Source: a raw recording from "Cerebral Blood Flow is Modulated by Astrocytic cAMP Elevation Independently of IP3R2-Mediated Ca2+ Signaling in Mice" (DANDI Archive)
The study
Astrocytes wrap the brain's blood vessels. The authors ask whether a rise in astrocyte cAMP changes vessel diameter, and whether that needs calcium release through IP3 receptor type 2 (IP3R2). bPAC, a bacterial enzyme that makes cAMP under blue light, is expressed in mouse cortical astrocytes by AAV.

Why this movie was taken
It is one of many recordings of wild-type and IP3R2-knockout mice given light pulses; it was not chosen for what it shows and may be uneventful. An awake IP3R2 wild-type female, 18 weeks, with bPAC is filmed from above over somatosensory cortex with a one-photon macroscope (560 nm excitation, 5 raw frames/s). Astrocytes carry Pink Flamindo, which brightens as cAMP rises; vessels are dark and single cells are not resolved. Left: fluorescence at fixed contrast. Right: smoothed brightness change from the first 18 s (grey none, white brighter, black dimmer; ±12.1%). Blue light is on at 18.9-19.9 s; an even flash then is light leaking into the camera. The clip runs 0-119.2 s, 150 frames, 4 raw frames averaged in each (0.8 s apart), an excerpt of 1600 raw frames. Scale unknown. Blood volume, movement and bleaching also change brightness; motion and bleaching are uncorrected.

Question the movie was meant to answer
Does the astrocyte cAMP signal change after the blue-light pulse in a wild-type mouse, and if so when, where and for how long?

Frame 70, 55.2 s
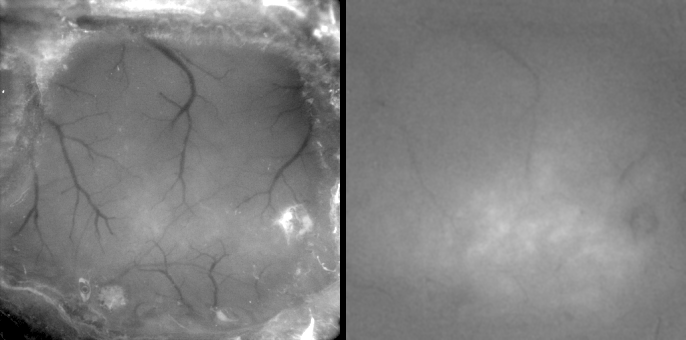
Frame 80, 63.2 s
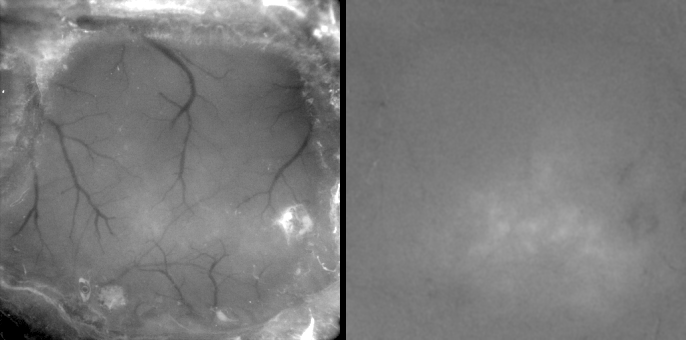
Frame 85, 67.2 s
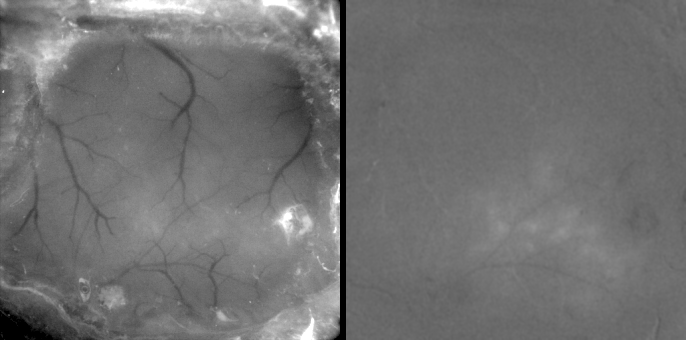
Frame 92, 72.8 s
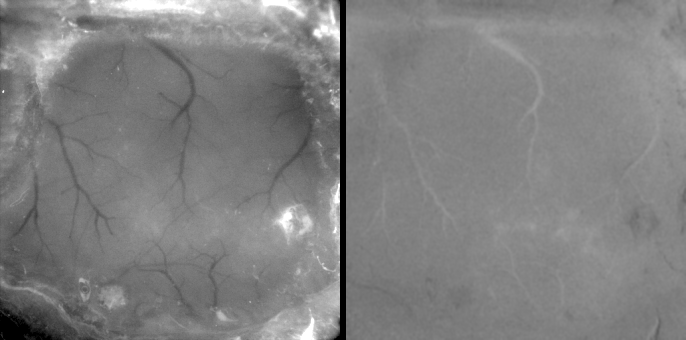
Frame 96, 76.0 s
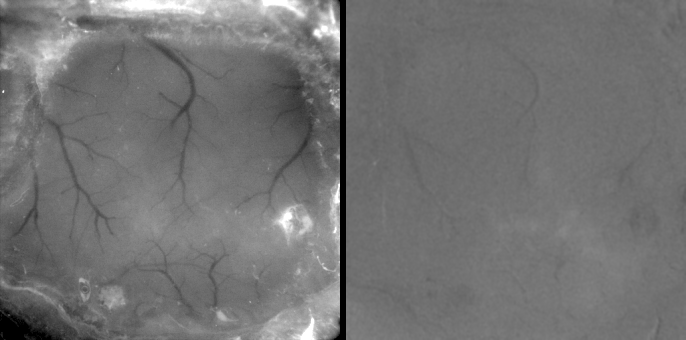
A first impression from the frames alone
The islands do not fade in proportion: the far-side group outlasts the original core. At the plateau and to about 57.6 s, Pink Flamindo is brightest in the inner core. By 68.0 s the far-side islands match it, and from 72.8 to 77.6 s they are the clearest remnants while the former core is almost level with surrounding cortex. The islands keep their positions, so the change is in relative brightness, not movement. A fixed sensor-expression map alone would scale every island by the same factor. A changing order suggests that groups of astrocytes clear cAMP at different rates, through phosphodiesterase activity, residual bPAC activity or volume diluting the cAMP. A sloping optical drift, or the thin branches darkening across the core at 67.2 and 71.2 s, could mimic part of it. The notes describe fixed islands but not this change in rank.

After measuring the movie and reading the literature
Some cortical spots keep their cAMP signal longer
After a flash of blue light raises cAMP in mouse astrocytes, the spots that are brightest at first are not the ones that stay bright longest, and the same pattern returns in a second recording of the same mouse, but whether spots break cAMP down at different speeds or simply made different amounts cannot be told from these movies.

The cause first: these movies cannot tell it. That needs several light doses, a map of the enzyme bPAC, or a phosphodiesterase inhibitor. What follows is what is seen.

After the pulse, cortical astrocytes brighten, stay near maximum for about 20 s and fade unevenly. In the lower-central patch two core islands lead four far-side islands by 2.5 points of dF/F at the plateau. At 66.4 s the groups are equal; at 72-80 s the far side leads by 0.47, where frames without a response give -0.05 to +0.18. The far island has the longer half-time in 8 of 8 pairs and is brighter late in 8 of 8, though only 5 of 8 late leads exceed the pair's own noise. In the second recording of this mouse half-times are longer in 8 of 8 pairs and the late rank is inverted in 6 of 8; the order of nine half-times repeats (Spearman 0.93). Islands picked on the other recording's peak map, which removes circular choice, give 48 of 54 and 51 of 60 longer half-times. The core's main island never becomes level with its surround, so the first reader overstated that part.

Could processing have made it? Jitter is at most 0.1 px; the result holds without drift correction and with vessel changes regressed out. The right panel clips at the plateau, so unclipped fluorescence was used. Averaging four raw frames is far faster than these decays. The clip ends at 119 s, so drift was measured only within it. One-photon light projects depth, and this matters: most of the core's early lead is a broad glow. Above their local surround the groups differ by only 0.2 and 0.13 points at peak. Even so, surround-subtracted half-times are longer on the far side in 7 of 8 pairs in each recording.

Unequal clearance would explain this, but so would unequal amounts of cAMP cleared at one rate; the two models fit equally (0.0102 against 0.0104, 0.0115 against 0.0116). Favouring amount, half-time and leaked blue light both rise rightward in 6 of 6 movies, five mice, both genotypes. Against it, their vertical trends disagree in 2 of 6, one mouse shows almost no link (r 0.22), and the leak does not predict the islands. I lean towards amount, at about even odds.

The islands were counted in one mouse only; other mice, including two knockouts, show regional differences. The nearest opened paper shows that light dose sets duration with this sensor and enzyme in cultured cells. New here is the repeatable mismatch, in living cortex, between where the signal peaks and where it lasts. The source paper could not be opened; only its record was read.

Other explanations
1) Groups of astrocytes that clear cAMP at different rates (first reader). About 25%. For: a rate-only model fits as well as dose-only (0.0104 against 0.0102; 0.0116 against 0.0115); fitted decay widths are larger on the far side (about 12 against 10 s in rec 1, 11 against 10 in rec 2); island differences survive subtraction of the local surround. Against: nothing here measures PDE activity; mixing of cells and depths in one-photon light also widens a decay; the shared rightward trend in 5 mice suggests the set-up.
2) Out-of-focus haze: a broad, faster-fading glow inflates the core's early lead. As sole cause about 15%; as a contributor very likely. For: above their local ring, far and core differ by only -0.20 (rec 1) and -0.13 (rec 2) at peak, against -2.5 and -2.0 in total signal, so most of the early lead is broad. Against: ring-subtracted half-times are still longer on the far side in 7 of 8 pairs in each recording (exception: B outlasts G), and the ring-subtracted late lead is +0.10 in both (null up to +0.04 and +0.08, so weak in rec 2).
3) Blood volume, drift, bleaching, motion, clipping: about 10%. Against: small jitter, equal end drift, vessel regression and omission of drift correction change nothing, same crossing in a second recording. Not excluded: a slow pulse-locked blood-volume change, since cAMP may itself change blood flow and there is no cAMP-independent channel.

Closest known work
Nearest: PMC5544736 (opened in passages): Pink Flamindo with bPAC in HeLa cells; amplitude and duration of the response depend on blue-light duration. Same sensor and enzyme; cultured cells, no map of decay over tissue. What is left as new: in living cortex, in one mouse, the places with the highest peak are not those with the longest signal, and the pattern repeats.
PMC8528867 (opened in passages): cAMP breakdown after uncaging varies considerably between HeLa cells and slows with PDE3A knockdown (85.5 against 37.9 s). Same idea of clearance differences; other cells, no bPAC, lifetime readout.
PMC8522238 (opened in passages): longer light pulses give larger and longer cAMP-gated currents with PACmn in neurons; current half-decay 10 s for bPAC. Same dose-to-duration logic; other cell and readout.
PMC6981284 (abstract opening only, not opened): astrocytic Ca2+ and cAMP in behaving mice; no light-driven cAMP in what was seen.

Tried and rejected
Ranking from the right panel: clips at the plateau. Motion, drift, disc size and vessel change as the cause: no effect. Circular choice of islands (they were first picked on the late map): repeated with islands picked on the peak map of the other recording; the effect stays, with exceptions. Haze as sole cause: ring-subtracted half-times keep the order in 7 of 8 pairs. Baseline brightness as predictor of duration: high-pass r 0.09 and 0.08. Leaked blue light as predictor of islands: none, though it follows the left-right gradient. A first rate-only fit in rec 2 (0.0232) was a local minimum; multi-start gave 0.0116, so it is no argument against rate differences. One common time course: clearly worse. A negative link between peak and late brightness among peak-picked islands: not significant (Spearman -0.15 and -0.25).

